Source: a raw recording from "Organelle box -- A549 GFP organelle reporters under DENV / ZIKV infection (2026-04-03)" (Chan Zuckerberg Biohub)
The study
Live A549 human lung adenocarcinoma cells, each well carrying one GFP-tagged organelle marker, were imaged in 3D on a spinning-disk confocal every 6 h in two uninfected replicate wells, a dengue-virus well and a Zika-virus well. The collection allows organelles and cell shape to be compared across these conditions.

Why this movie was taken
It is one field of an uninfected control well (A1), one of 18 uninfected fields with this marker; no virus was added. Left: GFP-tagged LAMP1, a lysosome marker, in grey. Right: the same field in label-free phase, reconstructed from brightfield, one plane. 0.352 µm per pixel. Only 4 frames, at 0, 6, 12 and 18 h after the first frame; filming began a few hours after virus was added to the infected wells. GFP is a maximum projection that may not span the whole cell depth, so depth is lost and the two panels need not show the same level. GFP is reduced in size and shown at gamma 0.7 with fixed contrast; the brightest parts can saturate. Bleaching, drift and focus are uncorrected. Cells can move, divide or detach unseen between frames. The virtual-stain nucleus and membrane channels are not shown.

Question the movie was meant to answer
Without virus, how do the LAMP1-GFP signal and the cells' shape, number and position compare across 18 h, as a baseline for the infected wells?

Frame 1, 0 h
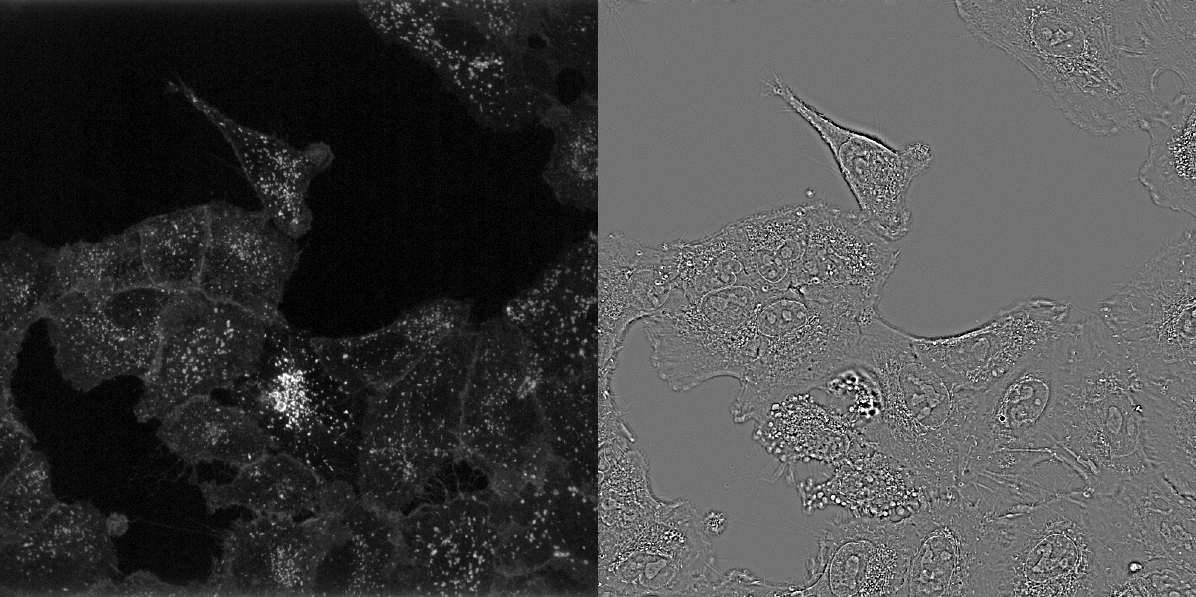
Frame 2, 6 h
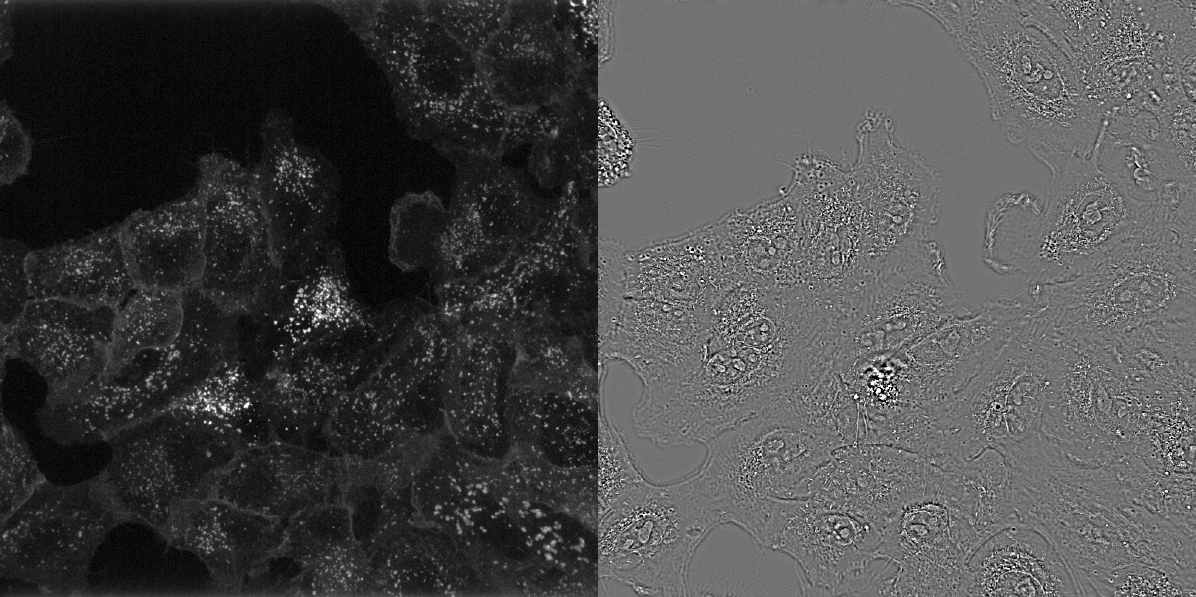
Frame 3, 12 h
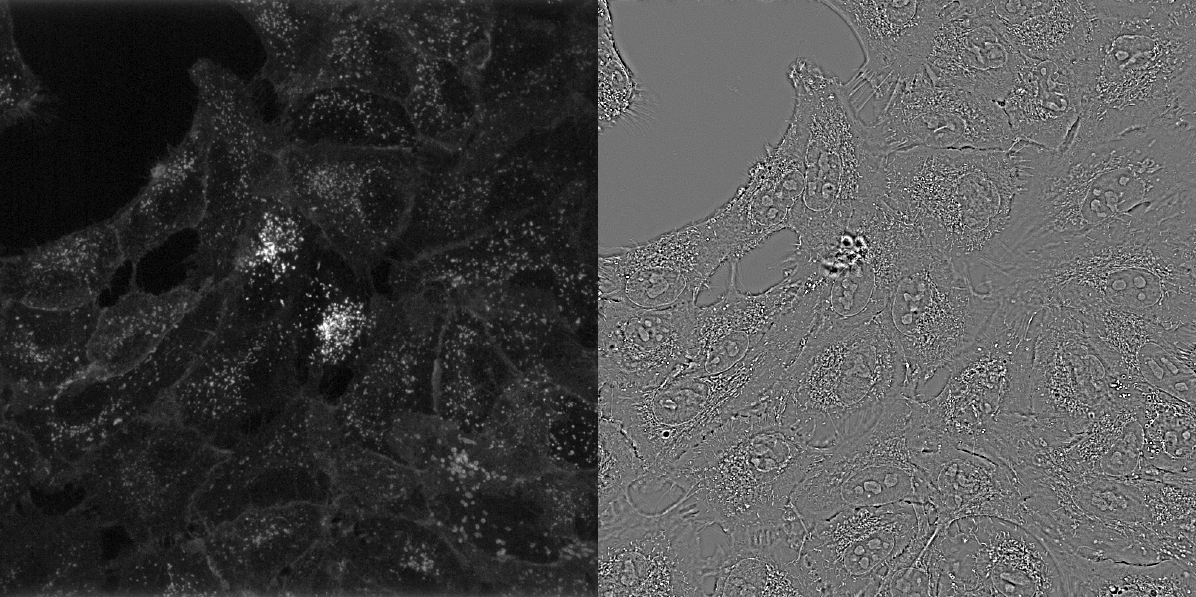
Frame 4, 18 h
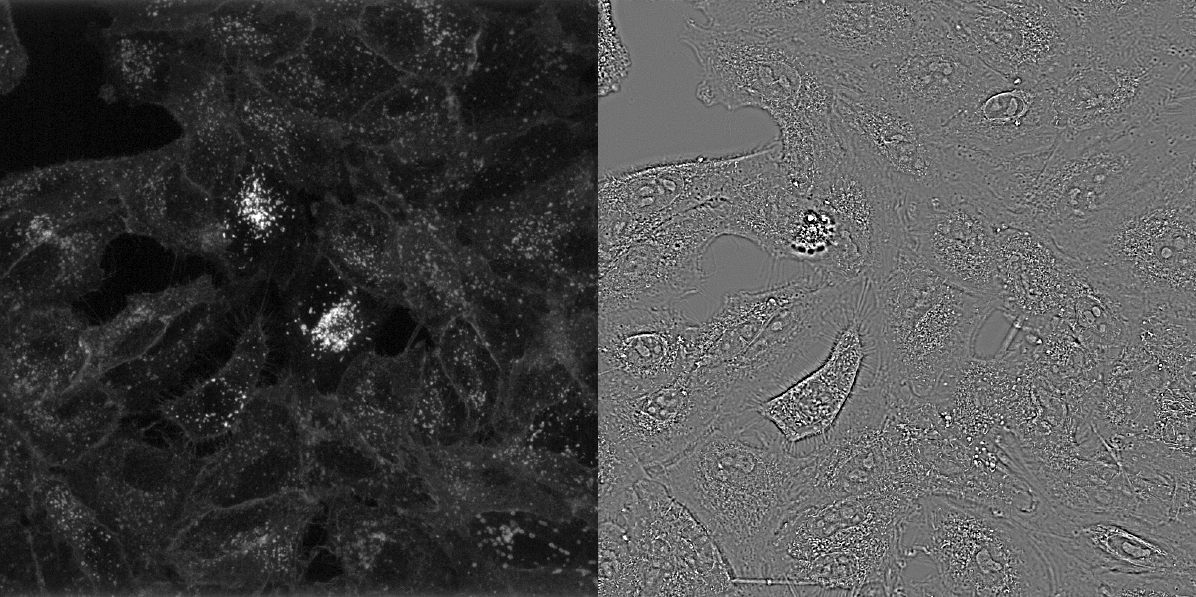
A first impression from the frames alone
Cells with the brightest lysosomes seem to have unusually little surface or diffuse LAMP1. Seen: the bright clusters sit in dark surroundings, clearest at 12 and 18 h, whereas neighbours with weaker puncta show a LAMP1 haze and outlined borders. Known: strong overexpression of lysosomal membrane proteins often sends more of them to the plasma membrane, so high expression alone would predict a brighter surface. Inference: these cells may differ in LAMP1 sorting, endocytosis, lysosomal exocytosis or lysosome number as well as tag dose. They could also carry a different tag insertion or be very thin around the cluster. The notes mention brightness but not this inverse pattern. Fixed contrast, saturation and unsegmented borders limit certainty.

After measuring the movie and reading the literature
Cells with brightest lysosomes show little LAMP1 haze
A few lung-cancer cells with unusually bright LAMP1-tagged lysosomes show less of the tag's faint glow over the rest of the cell: in 31 of 34 sightings of such bright clusters (about ten cells, four of six movies), the surroundings fell in the dimmest quarter of the field, and the cause is unknown.

What cannot be tested comes first. This single green channel cannot separate tagged LAMP1 from autofluorescence, or surface from internal haze. The record does not say how the reporter line was made. The cause is therefore open.

What is seen is a difference in where the green signal lies. Most A549 cells here show separate puncta, which should be lysosomes, over a faint haze with outlined borders. A few show a dense cluster of much brighter puncta in a dim cell. For each strict cluster I measured non-punctate signal in a surrounding ring, using only pixels that phase shows to be covered by cells, and ranked it against random rings in the same frame. Leaving out one debris-like object, 31 of 34 cluster sightings fell in the lowest quarter and 21 of 34 in the lowest tenth. They come from about ten cells followed over time, so they are not independent. The main movie gave 5 of 7. Hand-placed discs put bright-cell haze above ground at 0.19-0.63 of the neighbours' across seven frames, with overlapping values in five.

The dim areas are real cell: nuclei, granular cytoplasm and lamellae are visible there. Glare would brighten them. A maximum projection of unknown depth could still miss some membrane. A flat neighbour with normal haze in uninfected1_4 argues against cell shape alone.

Several measurements limit the claim. Three sightings were not low. With a lower brightness threshold the pattern weakens to 41 of 55. Neither B1 field has such bright cells, and only 2 of 8 weaker clusters there are dim around. Across frames, puncta and haze are unrelated or weakly positive. So this is a property of the brightest cells in the A1, C1 and D1 fields opened, not a rule for A549 cells. In the joint plot they form a separate low-haze arm. Virus is not required.

I infer that a reporter subclone or mixed-in line is most likely, with autofluorescent storage material and altered LAMP1 traffic as live rivals. One cluster becomes two in both A1 movies, but 6 h gaps, a probably binucleate cell and one cluster without clearly dark surroundings leave inheritance unproven.

The nearest paper I opened shows surface LAMP1 rising when Arl8b is lost, and senescent cells also raise surface LAMP1; both run the other way. I found no report of this class, in searches of open titles and abstracts only. In practice such cells should be flagged before LAMP1 intensity is compared between wells. An empty-channel autofluorescence image, surface against total LAMP1 staining and genotyping of sorted bright cells would decide the cause.

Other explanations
1. True LAMP1 traffic state with a normal tag (more endocytosis, more direct delivery, less lysosomal exocytosis, expanded lysosomes), about 20%. For: low haze with high lysosomal signal. Against: nothing excludes it and nothing specifically favours it.

2. Autofluorescent lysosomal material (lipofuscin-like or lamellar bodies) in cells with little or no tagged LAMP1, about 25%. For: gives bright granules and near-ground haze without any sorting change. Against: haze stays above the bare gap, though scatter could supply that. Not excluded.

3. Geometry or projection, about 10%. The GFP is a maximum projection of unknown depth; membranes outside the range would be lost, and flat cells lack the side-on borders that look bright in taller cells. Against: a flat, well-spread neighbour in uninfected1_4 has haze 34-43 vs 19-23 in the bright cell's lamella, and glare raises rather than lowers haze.

4. Bare ground: refuted by phase. Display gamma and saturation: cannot darken the haze, which is far from saturation and on one fixed scale.

5. Virus: not required, since uninfected A1 cells show it. Frequencies between wells cannot be compared from 1-2 fields each.

6. Dying cells or debris: fits the DENV_4 object near (570,485), excluded. The main movie's refractile granules are offset from the GFP cluster.

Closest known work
Nearest opened: PMC13193097 (passages). New LAMP1 goes mainly through the plasma membrane, and Arl8b loss raises surface LAMP1 and impairs lysosomal delivery. Same: the surface and lysosomal pools can shift against each other. Differs: an induced knockdown, opposite direction, other cell lines. Left as new: an unprompted class of cells in an A549 reporter culture with bright puncta and low haze, described but not explained.

PMC12419843 (passages): senescent cells raise cytoplasmic and surface LAMP1. Same: high-LAMP1 cells. Differs: surface rises.

PMC13102219 (passages): ectopic tagged LAMP1 and Rab11 form an artefactual shared compartment. Same: tag dose alters distribution. Differs: no such cell class.

PMC10958172 (passages): knock-in protocol; nothing on this pattern in the passages read.

PMC11809577 (not opened, abstract): VPS41/Arl8b LAMP carriers, a mechanistic lead only. PMC9577959 (not opened, abstract): more lysosomal mass in senescence, no surface comparison in the abstract.

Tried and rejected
A general inverse relation between puncta and haze: rejected, since disc rho is -0.12 to +0.45 across 24 frames and moderately bright clusters in B1 do not show it (2 of 8).

Inheritance by daughter cells, stated more firmly in my first version, is narrowed to a possibility.

Main 6 h: the haze immediately beside the clusters is high (61), from glare and overlapping neighbours.

DENV_4 at 12 and 18 h: the strict detector found only the debris-like object. Looser clusters there ranked 72nd, 4th, 16th and 1st percentile.

Hand-placed discs: few, and some neighbour discs fell on gaps or puncta. Kept for effect size only.

Detector check: it also reports bright-haze clusters, for example uninfected2_8 12 h at the 100th percentile and uninfected2_1 0 h, a bright-edged cell at the 99th.

A first version of the ring count gave no output and was rerun with faster code. Per-cell segmentation was impossible without the membrane channel; borders were judged by eye only.

